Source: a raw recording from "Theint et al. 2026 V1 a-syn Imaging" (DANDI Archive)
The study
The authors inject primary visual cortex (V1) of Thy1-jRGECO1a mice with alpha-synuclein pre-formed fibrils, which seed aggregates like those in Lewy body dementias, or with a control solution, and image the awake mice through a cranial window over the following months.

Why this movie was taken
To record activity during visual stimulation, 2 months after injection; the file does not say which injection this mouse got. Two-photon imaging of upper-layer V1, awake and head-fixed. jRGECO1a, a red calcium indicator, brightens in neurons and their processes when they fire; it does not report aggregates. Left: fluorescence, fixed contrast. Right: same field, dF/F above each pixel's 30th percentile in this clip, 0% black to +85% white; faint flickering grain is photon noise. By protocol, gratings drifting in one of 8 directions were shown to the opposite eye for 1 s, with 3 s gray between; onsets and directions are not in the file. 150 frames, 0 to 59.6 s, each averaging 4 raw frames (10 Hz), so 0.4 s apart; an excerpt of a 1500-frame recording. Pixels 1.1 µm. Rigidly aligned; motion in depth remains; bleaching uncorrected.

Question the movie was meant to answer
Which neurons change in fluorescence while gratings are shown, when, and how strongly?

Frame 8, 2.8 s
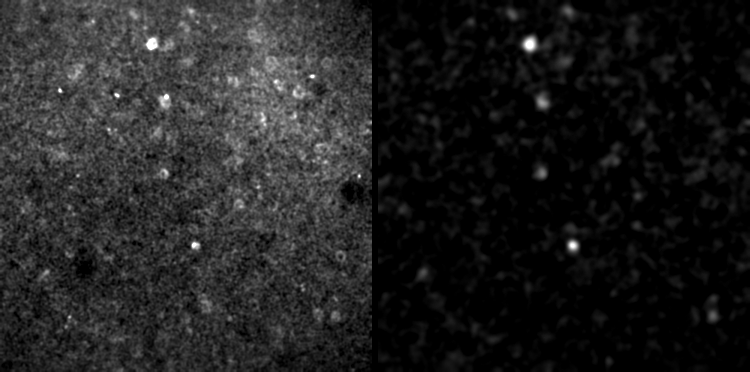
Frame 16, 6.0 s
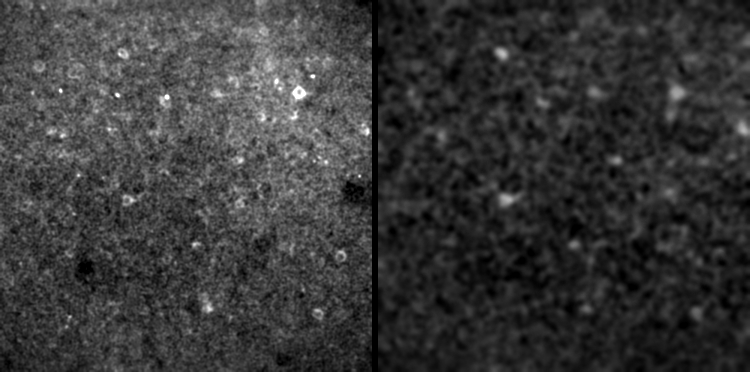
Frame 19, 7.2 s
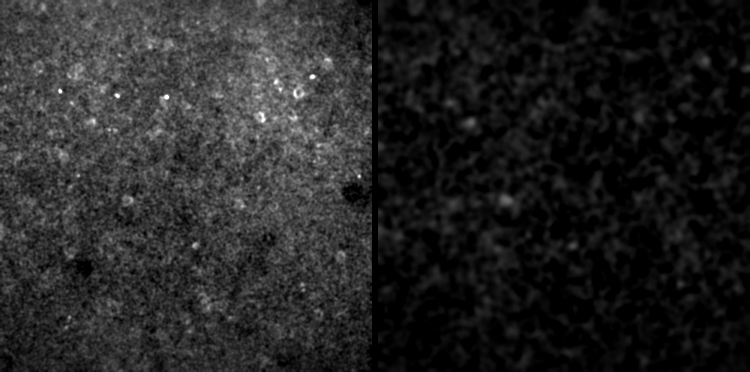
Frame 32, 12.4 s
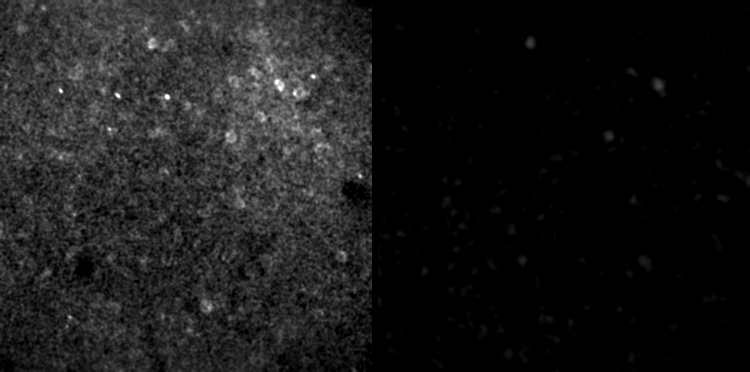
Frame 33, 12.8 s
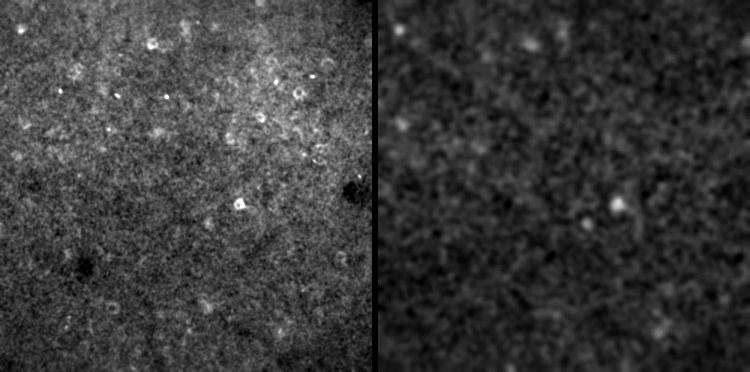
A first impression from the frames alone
Four leading neurons each have two stimulus slots, always three slots (12 s) apart, then five slots (20 s) to the repeat. Seen: the near-top soma leads at 2.8, 14.8, 34.4 and 46.4 s. The central neuron is up at about 6.0-6.8, 18.4, 38.8 and 50.8 s, the edge soma at 10.0, 22.4, 42.4 and 54.4 s, and the brighter-region soma at 6.0, 26.0, 38.0 and 58.0 s. The gaps are about 12, 20, 12 s, or 20, 12, 20 s for the last cell. Numbering slots from 2.8 s, the pairs are 0-3, 1-4, 2-5 and 6-1. The summary suggests opposite directions, but slot 1 has only one opposite, so it cannot be that of both slots 4 and 6 in an eight-direction set. A constant lag of three would arise if the sequence advanced by a fixed 135 or 225 degrees: slots three apart would then be neighbouring directions and slots four apart opposite ones. The cells would then be broadly direction-tuned rather than symmetric for orientation. This is inference; a shuffled order that happens to repeat remains possible, and four cells are few.

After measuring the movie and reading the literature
Paired responses hint at the hidden grating order
In this one-minute clip, neurons in a mouse's visual cortex respond at the same places in a 32-second round of eight gratings, and 24 of the 30 cells with two preferred places have them three gratings apart, probably because of the undisclosed order of directions combined with ordinary tuning.

The test that would settle the order of directions, comparison with the stimulus log, cannot be run; nor can the full 1500-frame recording be folded. What follows concerns a one-minute excerpt holding one full 32-s cycle and seven of the eight slots of a second.

The responses are real. All 16 stated brightenings of the four named cell bodies are present, at 13 to 24 times pixel noise, and whole somata light up. Traces across the field repeat at 32 s, the length of eight four-second trials, so the eight gratings evidently came in the same order in both cycles.

The spacing extends beyond the four cells. Of 48 reliable, clearly responding spots, 30 have a reproducible second slot, and 24 of those 30 have it three slots away. With close neighbours removed it is 22 of 27. In a cross-validated test without reliability selection, the folded response three slots away exceeds that at one or two, but the effect comes mainly from five slots after the peak; three slots after is not significant alone.

The reader infers a fixed step of 135 or 225 degrees. This ordering ranks first of 2520 at three of four reliability cuts and fifth at the other. Several results go against it. It is first in only 30% of cell bootstraps, and seventh once the named cells are removed. Four pairs, 0-3, 1-6, 2-5 and 4-7, are stronger than the other lag-three pairs and use each slot once, as opposite directions in an irregular order would; 16 of the 30 cells fall on them. The expected response to the opposite direction, four slots away, is not significant in cross-validation. I therefore put the fixed step at 45% and the irregular order at 40%. Whether the cells are tuned to direction or to orientation is unresolved.

Elsewhere, 2 of 4 other grating movies (mice 627 and 969) show the lag-three excess, without a lag-four excess. Mouse 899 and the same mouse at six months do not, but barely repeat at 32 s; the spontaneous movie does not.

Processing is an unlikely cause. Averaging four raw frames only blurs timing within 0.4 s, alignment was rigid, no frames are duplicated, and off-cell pixels show little. The short excerpt does limit the inference: each slot is seen twice, one only once, and slower state changes could bias tuning.

The source paper could not be opened. The nearest paper opened, PMC4338011, describes the same kind of tuning with known stimuli. What remains new is a tentative reading of a missing stimulus order. Nothing here bears on alpha-synuclein.

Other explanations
1. A shuffled order repeated every 32 s, with opposite directions at 0-3, 1-6, 2-5 and 4-7 (about 40%). For: best of 105 matchings, using each slot once (mean r 0.14, shuffle p 0/500); explains the even/odd difference; needs only orientation tuning; 16 of 30 two-slot cells and 3 of the 4 named cells fall on these pairs; lag 4 need not be raised, as in mice 627 and 969. Against: 8 further cells lie on the other lag-3 pairs (3-6, 1-4, 2-7), so those must be neighbours, yet adjacent slots with the same implied spacing are very dissimilar; its best order gives an odd tuning curve (90 degrees -0.10 above 45 degrees -0.20).
2. Another repeating order (about 13%). For: bootstraps do not fix the order. Against: no sensible ordering fits better at any cut.
3. Movement, flicker or duplicated frames (about 2%). For: off-cell pixels carry 0.076 at 32 s, so some signal spreads. Against: off-cell pixels at most 0.029 at other slot lags; no duplicates, largest residual frame-pair correlation 0.32.
4. Alpha-synuclein effect: not testable; injection unknown.

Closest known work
Nearest opened: PMC4338011 (passages read). Awake mouse V1, gratings in 8 directions; direction-selective cells with a smaller response to the opposite direction. Same: one preferred and one weaker second stimulus. Differs: labels known, order not inferred.
PMC7092962 (passages read): superficial layer 2/3 cells have a relatively large opposite-direction response, two-peaked population curves. Differs: labelled stimuli.
PMC10959658 (passages read): V1 population activity to rotated stimuli forms a circle. Same: similarity between responses recovers a circular stimulus variable. Differs: labels known, many more cells.
PMC8643497 (opened, no passage matched grating or direction): alpha-synuclein seeding and cortical circuit function in vivo.
What is left as new: only a tentative reading of this dataset's missing stimulus order, not new biology.

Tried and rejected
- First cross-validated curve (peak from cycle 1 only, 38 spots): lag 3 was 1.05, no higher than lag 1 at 1.09; lag 5 was 3.2. Replaced by the symmetric version with 54 spots, which supports folded lag 3 but not +3 alone.
- Main-movie template against other movies over all phases and rotations: up to 0.61 in mice 627 and 969, 0.41 and 0.39 in the two others, 0.31 in the spontaneous clip; too many choices to count as proof.
- Orientation matching in other movies: only mouse 899 below p 0.05 (0.024), with a different matching and lag 4 raised (p 0.004); mouse 627 and 969 lag 3 p 0.116 and 0.086 by this method.
- Peak-aligned curves in other movies: noisy and phase-dependent.
- Absolute alignment of slots between recordings: trial phase differs.
- Stimulus log and full 1500 frames: unavailable.

